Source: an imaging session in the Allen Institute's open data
# Running changes which VIP cells answer a missing picture

VIP interneurons in visual cortex are known for two things: they become active when a mouse runs, and they become active when a familiar picture fails to appear on time. One might expect the two drives to reinforce each other. In this mouse they did so in only some cells. In the second half of an hour of pictures, three of eleven VIP cells answered a missing picture while the animal sat still and gave no answer at all while it ran. Five others answered two to seven times more strongly during running. The population's average response hardly changed, but different cells were producing it.

The response also grew about fourfold over that hour, in which nothing was asked of the mouse and nothing was rewarded. When the pictures finally stopped, the population became more active than in any half-minute of the hour, although the mouse stayed put. Together these observations suggest cells that are held down by the picture stream, and whose escape from it depends on their recent history and on the animal's state.

## The circuit and the experiment

VIP cells are inhibitory neurons named for the vasoactive intestinal peptide they make. Other work shows that they inhibit somatostatin interneurons, which in turn inhibit pyramidal cells, so VIP activity tends to release the cortex's excitatory neurons. Somatostatin cells inhibit VIP cells in return. The two types have opposite tastes: high-contrast patterns drive somatostatin cells and suppress VIP cells, which prefer faint ones (Millman and colleagues, eLife, 2020).

The cells here lay 175 micrometres deep in primary visual cortex, in layer 2/3 of a four-month-old female mouse. They carried the calcium indicator GCaMP6f and were imaged 31 times a second. The mouse had been trained to lick for water when a repeating picture changed, and knew the eight photographs from twelve earlier sessions. This was its first passive session, with no water on offer, and only its third with omitted pictures.

Each picture appeared for a quarter of a second, followed by half a second of grey. Over an hour the picture changed 357 times and was omitted 182 times. Five minutes of grey screen came before and after, and ten showings of a 30-second film ended the session. The mouse ran of its own accord for 29% of the picture hour.

Activity is the rise in a cell's own fluorescence, given as a percentage of the total resting signal. Most of that total is background, so the percentages understate the true changes, especially in dim cells. An "omission response" is the rise reached about half to three-quarters of a second after the missing picture was due. All measurements come from this one field in one mouse, and no somatostatin or pyramidal cells were recorded.

## Running abolishes the omission response in three cells

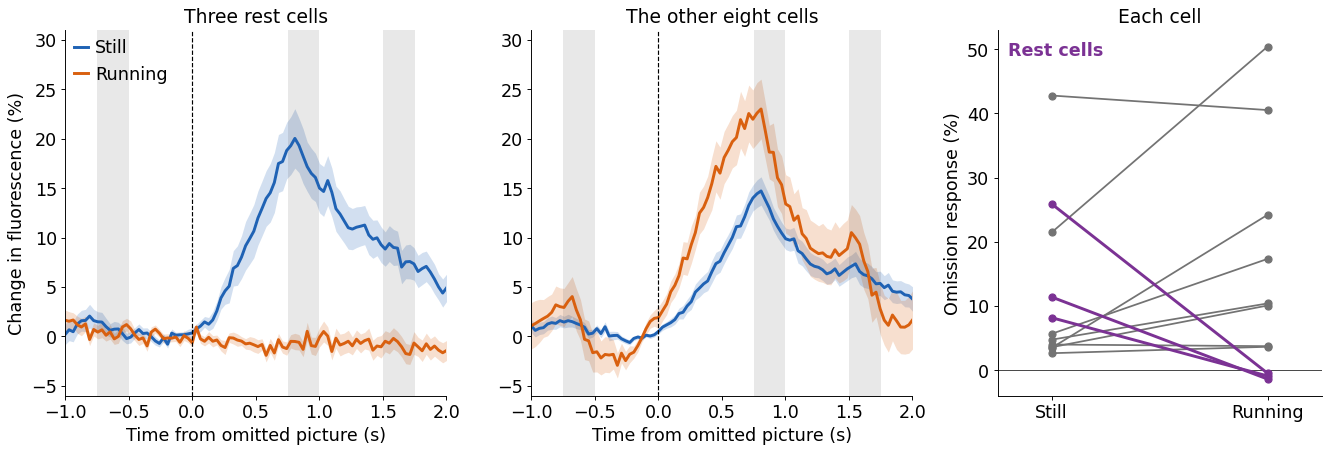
The figure shows the second half-hour, when responses were strong and the mouse alternated between rest and running. Grey bars mark pictures, and shading around the curves is the standard error. Three cells, called the rest cells here, rose by 8%, 11% and 26% after omissions in the still mouse. During running, each changed by about −1%. At least one of them rose by more than 10% on 37 of 61 still omissions. None clearly passed that mark on any of 29 running omissions, which fell in six spells of running.

Five other cells went the opposite way, the most extreme from 3% at rest to 24% during running. The remaining three showed no clear difference. Across all eleven, the response averaged 12% at rest and 14% during running, so a recording that pooled the cells would have missed the exchange. The rest cells were picked out after the fact, but each cell's preference for rest or running repeated closely between the earlier and later of these omissions (correlation 0.94). The weak responses of the first half-hour gave little hint of the pattern (0.33).

The rest cells differed outside omissions too. Running raised the average activity of the other eight from 5% to 28%, while the rest cells stayed near 4%. They also fluctuated together, with a correlation of 0.53 among themselves against 0.20 with the others. Two of them lay more than half the field apart, so this was not light spilling between neighbours.

The responses at rest were not caused by fidgeting, since they were just as large when the wheel stayed still for three seconds on either side. Running shifted the eye, but the difference remained at similar horizontal eye positions and, at about half its size, at similar vertical ones. Arousal, however, cannot be separated from running. The pupil was a quarter wider during runs, and even at rest the three cells responded more when it was narrower (rank correlation −0.40). Their omission response may really depend on low arousal.

A plausible mechanism is a difference in receptors. Bugeon and colleagues (Nature, 2022) found that most VIP cells in visual cortex are more active during running, but that one molecular type, thought to lie in layer 1 above the cells studied here, does the opposite. Across interneuron types, such preferences tracked the expression of excitatory and inhibitory acetylcholine receptors. The acetylcholine of active states could therefore lift some VIP cells and restrain others. Alternatively, the running-activated cells could inhibit the rest cells. Both are guesses, as the molecular identity of these cells is unknown. The enlargement in the five cells also deserves caution, because the indicator can give a larger signal per spike in an already active cell.

## Pictures suppress the cells and gaps release them

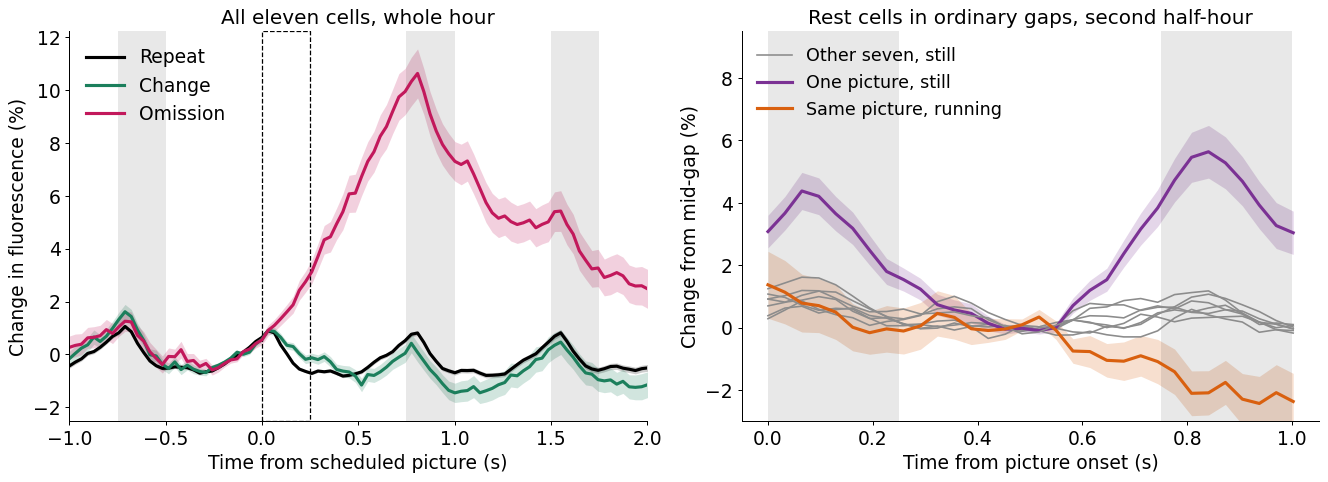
The left panel shows the basic pattern, already described for familiar pictures in mice performing the task (Garrett and colleagues, eLife, 2020). Here it appeared without reward. Pictures clearly suppressed ten of the eleven cells. Activity inferred from the calcium signal fell to about a fifth of its preceding level within 100 milliseconds. Fluorescence began climbing again about a quarter of a second after the picture ended.

When the next picture was omitted, the climb continued, with no step at the moment the picture was due. It peaked about 60 milliseconds after the following picture arrived. All eleven cells showed an omission response, averaging 8% over the hour.

A change of picture, the event this mouse had been trained to report, did little and produced no overall excitation. It only slowed the usual dip, which was 0.7% instead of 1.3% as the picture ended but just as deep a quarter of a second later. The probable mechanism is that any of these pictures recruits inhibition, perhaps from somatostatin cells, and that VIP cells recover for as long as the screen stays blank. Electrical recordings in the same task likewise find that visual cortical firing ramps through an omission without interruption (Nitzan and Buzsáki, Science Advances, 2025).

## One picture leaves a stronger rebound than the rest

The right panel shows that the gaps were not all alike, although the screen was the same grey in each. In the still mouse during the second half-hour, the rest cells began climbing late in the ordinary gap after one particular photograph, and had risen by 4.8% as the next flash arrived. After the other seven they rose by only 0.6%. The rise exceeded that figure in 18 of the 19 separate stretches of the favoured photograph, and it disappeared during running, just as the omission response did.

Two of the rest cells carried most of this effect, and two cells outside the group favoured the same photograph. The preference is therefore a property of part of the local circuit and not a badge of the rest cells. It was much less clear in omissions and in the last gap before a change, where each picture contributed only a few trials.

A pure clock counting down to the next flash should not care which picture came last. These cells did. A reasonable guess is that this photograph strongly drives or adapts their inputs, leaving an imbalance that favours them about 300 milliseconds after it disappears.

## The omission response grows during the hour

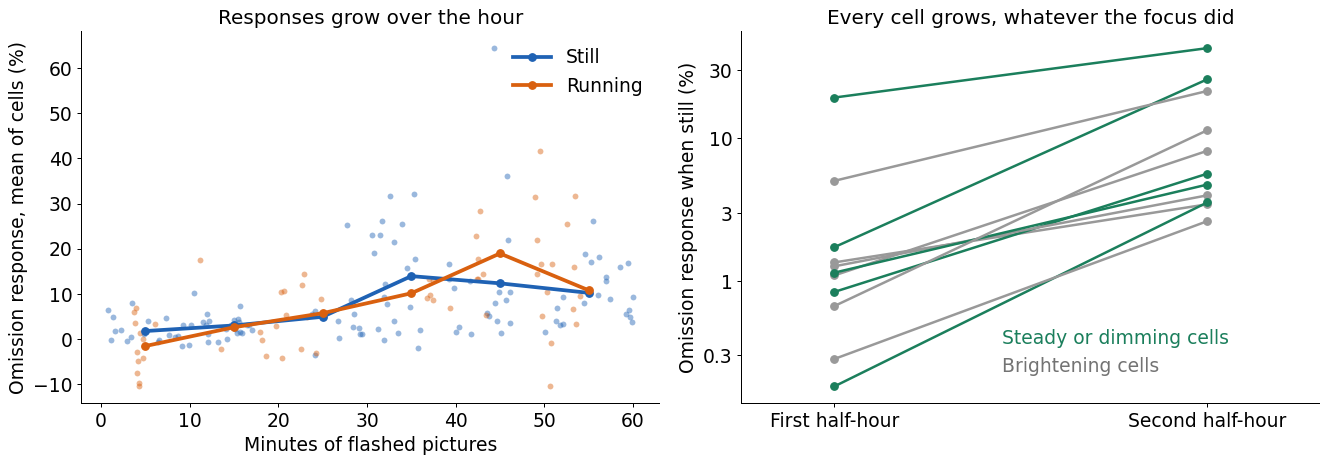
A repeated, unrewarded event might be expected to lose its effect. Omissions gained effect instead. In the still mouse the average response rose from 3% in the first half-hour to 12% in the second, and it rose in all eleven cells. During running it went from 2% to 14%. In the left panel each dot is one omission, and in the right each line is one cell, on a logarithmic scale. At rest the growth was steepest around the half-hour mark, a few minutes after the session's longest run, and then levelled off. Before then the rest cells had barely responded, averaging about 1%.

The obvious rival is a drifting focus, and the focus evidently did drift. Six cells became roughly twice as bright between the two halves, two dimmed by a third, and three held nearly steady. Yet the five steady or dimming cells also increased their response, from 4.6% to 16.5%. The diffuse signal from the fine VIP processes around the cells should depend less on focus. Its omission response grew more than fourfold, while its response to running stayed the same. Nor does pupil size account for the growth: at matched widths the cells' response still rose from 3.5% to 12%.

The change was not wholly specific to omissions. The small climb in ordinary gaps doubled at rest, and the cell bodies' activity during running rose from 17% to 27%, so general excitability or focus may contribute something. One possibility is that thousands of flashes gradually weaken the inhibition that outlasts each picture, letting VIP cells escape sooner. Others are a slow change in neuromodulation that the pupil does not reveal, or learning of the rhythm. One session cannot choose among them.

## When the flashes stop, the cells stay on

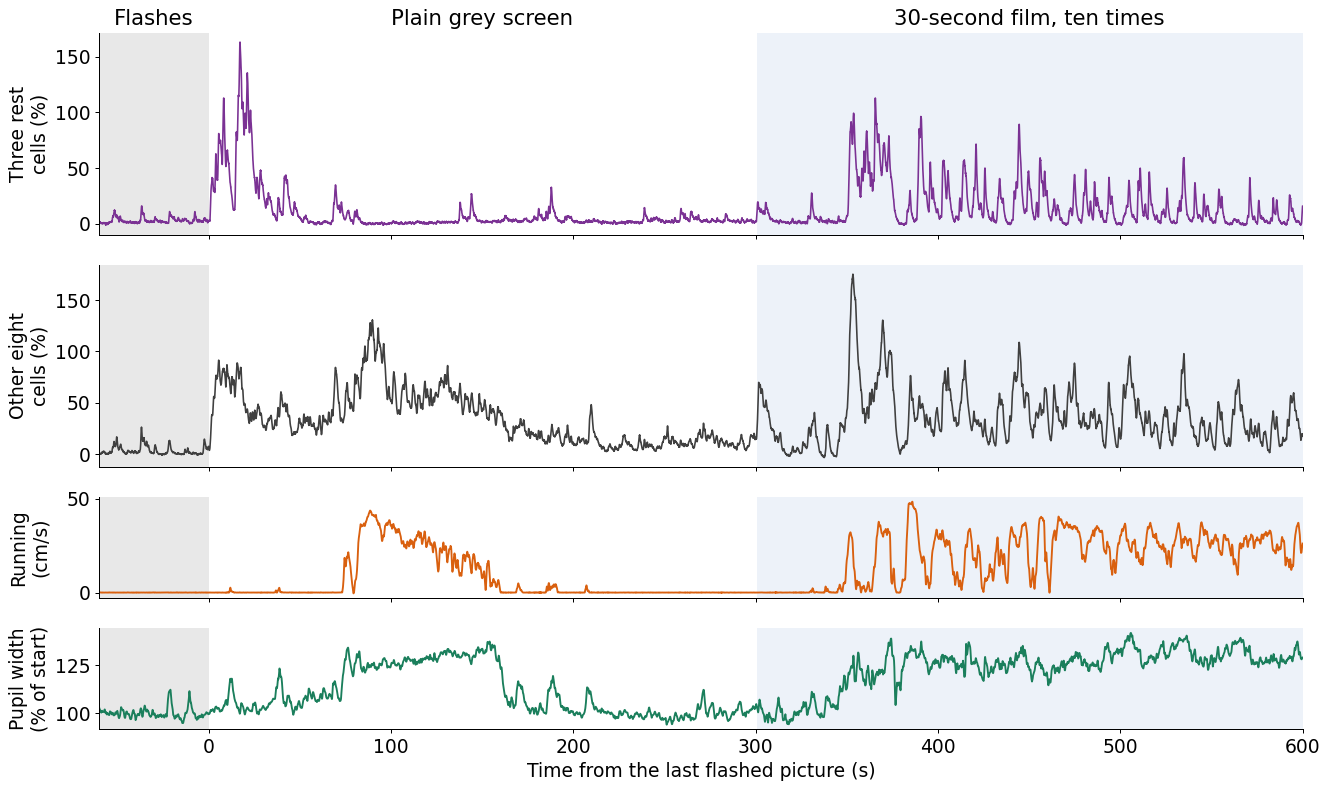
The end of the picture stream acted as an omission that never finished. In the last minute of flashes the eleven cells averaged 3%. From one to nine seconds after the last picture they averaged 65%, while the wheel was motionless and the pupil had widened by only 2%. Every cell rose over the first half-minute. That half-minute averaged 58%, whereas no half-minute of the preceding hour had exceeded 41%, even during running.

The ordinary omission response thus appears to be only the beginning of a much larger rise, normally cut short by the next picture. Grey alone does not explain it. By the last minute of the closing grey period the cells had settled to 10%. On the grey screen that opened the session, when most were dimmer, they averaged 6% in the still mouse.

The two groups then parted. The rest cells subsided within about a minute, while the other eight remained active at about 30%. When the mouse began running, 74 seconds after the last picture, the eight climbed to 65% over the main part of the run and the rest cells stayed at 2%. Running therefore separated the groups even with no pictures on the screen.

This transition happened only once. Its slow decay suggests a circuit that had adapted to an hour of stimulation and overshot when the stimulation ended. A brief error signal tied to one missing picture would not last so long, although a sustained signal that the context has changed remains possible.

## A film drives every cell, including the rest cells during running

The right half of the same figure limits any simple account. The cells that photographs suppressed were strongly active at particular moments of the film. Over the last eight showings, all eleven repeated their pattern from one showing to the next, with correlations of 0.34 to 0.68. Running speed itself barely repeated (0.10), and the cells' reliability was almost unchanged after allowing for speed and pupil size. Different cells peaked at different moments, so they were not simply sharing one arousal signal.

The mouse ran for 96% of those showings, and the rest cells nevertheless reached average peaks of 35% to 86%. Running therefore neither silences them outright nor moves them out of focus. It removes their response to gaps while leaving them open to other visual drive. Their distinctness also faded, with their correlation to the other eight rising to 0.48.

Indeed, the film did little to the rest cells until the mouse ran. The animal sat still through the first 48 seconds of film, and they averaged 4%, hardly above their 3% on the preceding grey. In the half-minute after it set off they averaged 48%. This switch happened only once, but it is the reverse of their behaviour in the gaps, so they are not simply cells of quiet states. Their mean activity then declined, from 36% on the third showing to 7% on the last, which could reflect adaptation or a slow effect of sustained running.

The film may contain the faint, moving patterns that VIP cells are known to prefer, which could overcome a restraint that blocks the weaker rebound. The film's frames were not available to test this.

## No cell was unresponsive, and three stood apart

Every cell responded to both omissions and the film. That need not hold for VIP cells generally, since a silent cell is easily missed in imaging. It also depended on when one looked: in the first ten minutes, when many were still dim, ten of the eleven had omission responses below 2% at rest.

The exception was the brightest cell, which already responded by 15%. Much of that lead was optical, since it began the session about ten times brighter than the typical cell. Relative to each cell's own brightness, its early response was only about twice the next largest. Its response too doubled between the half-hours. In the second it answered 82% of omissions at rest with a rise above 10%, and responded equally during running. It may simply sit somewhat closer to firing threshold than its neighbours.

A second cell preferred slow walking. From about twenty minutes onward it averaged 22% at 5 to 12 centimetres per second but 4% above 28, a range over which another cell climbed from 40% to 113%. The preference did not hold in every run, so it is tentative. A third cell was the only one to respond detectably more to a changed picture than to a repeat over the following half-second, and then by just 0.9%.

## What this suggests about the circuit

In this mouse, VIP activity reflected how long the screen had been blank, which picture had just ended, how far the session had progressed and whether the animal was running. Release from visual suppression, with a rebound shaped by adaptation, could explain much of this without a prediction of the next picture. The pictures always came at one rhythm, however, so prediction was not directly tested.

The most distinctive result is that a nearly constant population response concealed a change in the cells producing it. The rest cells' preference for stillness belonged to the gaps and did not carry over to the film. If they and the running-enhanced cells contact different targets, the same gap in visual input would release different parts of the cortical network in a resting and a running animal. That is a conjecture from three cells and five, and testing it requires knowing their molecular types and their connections.

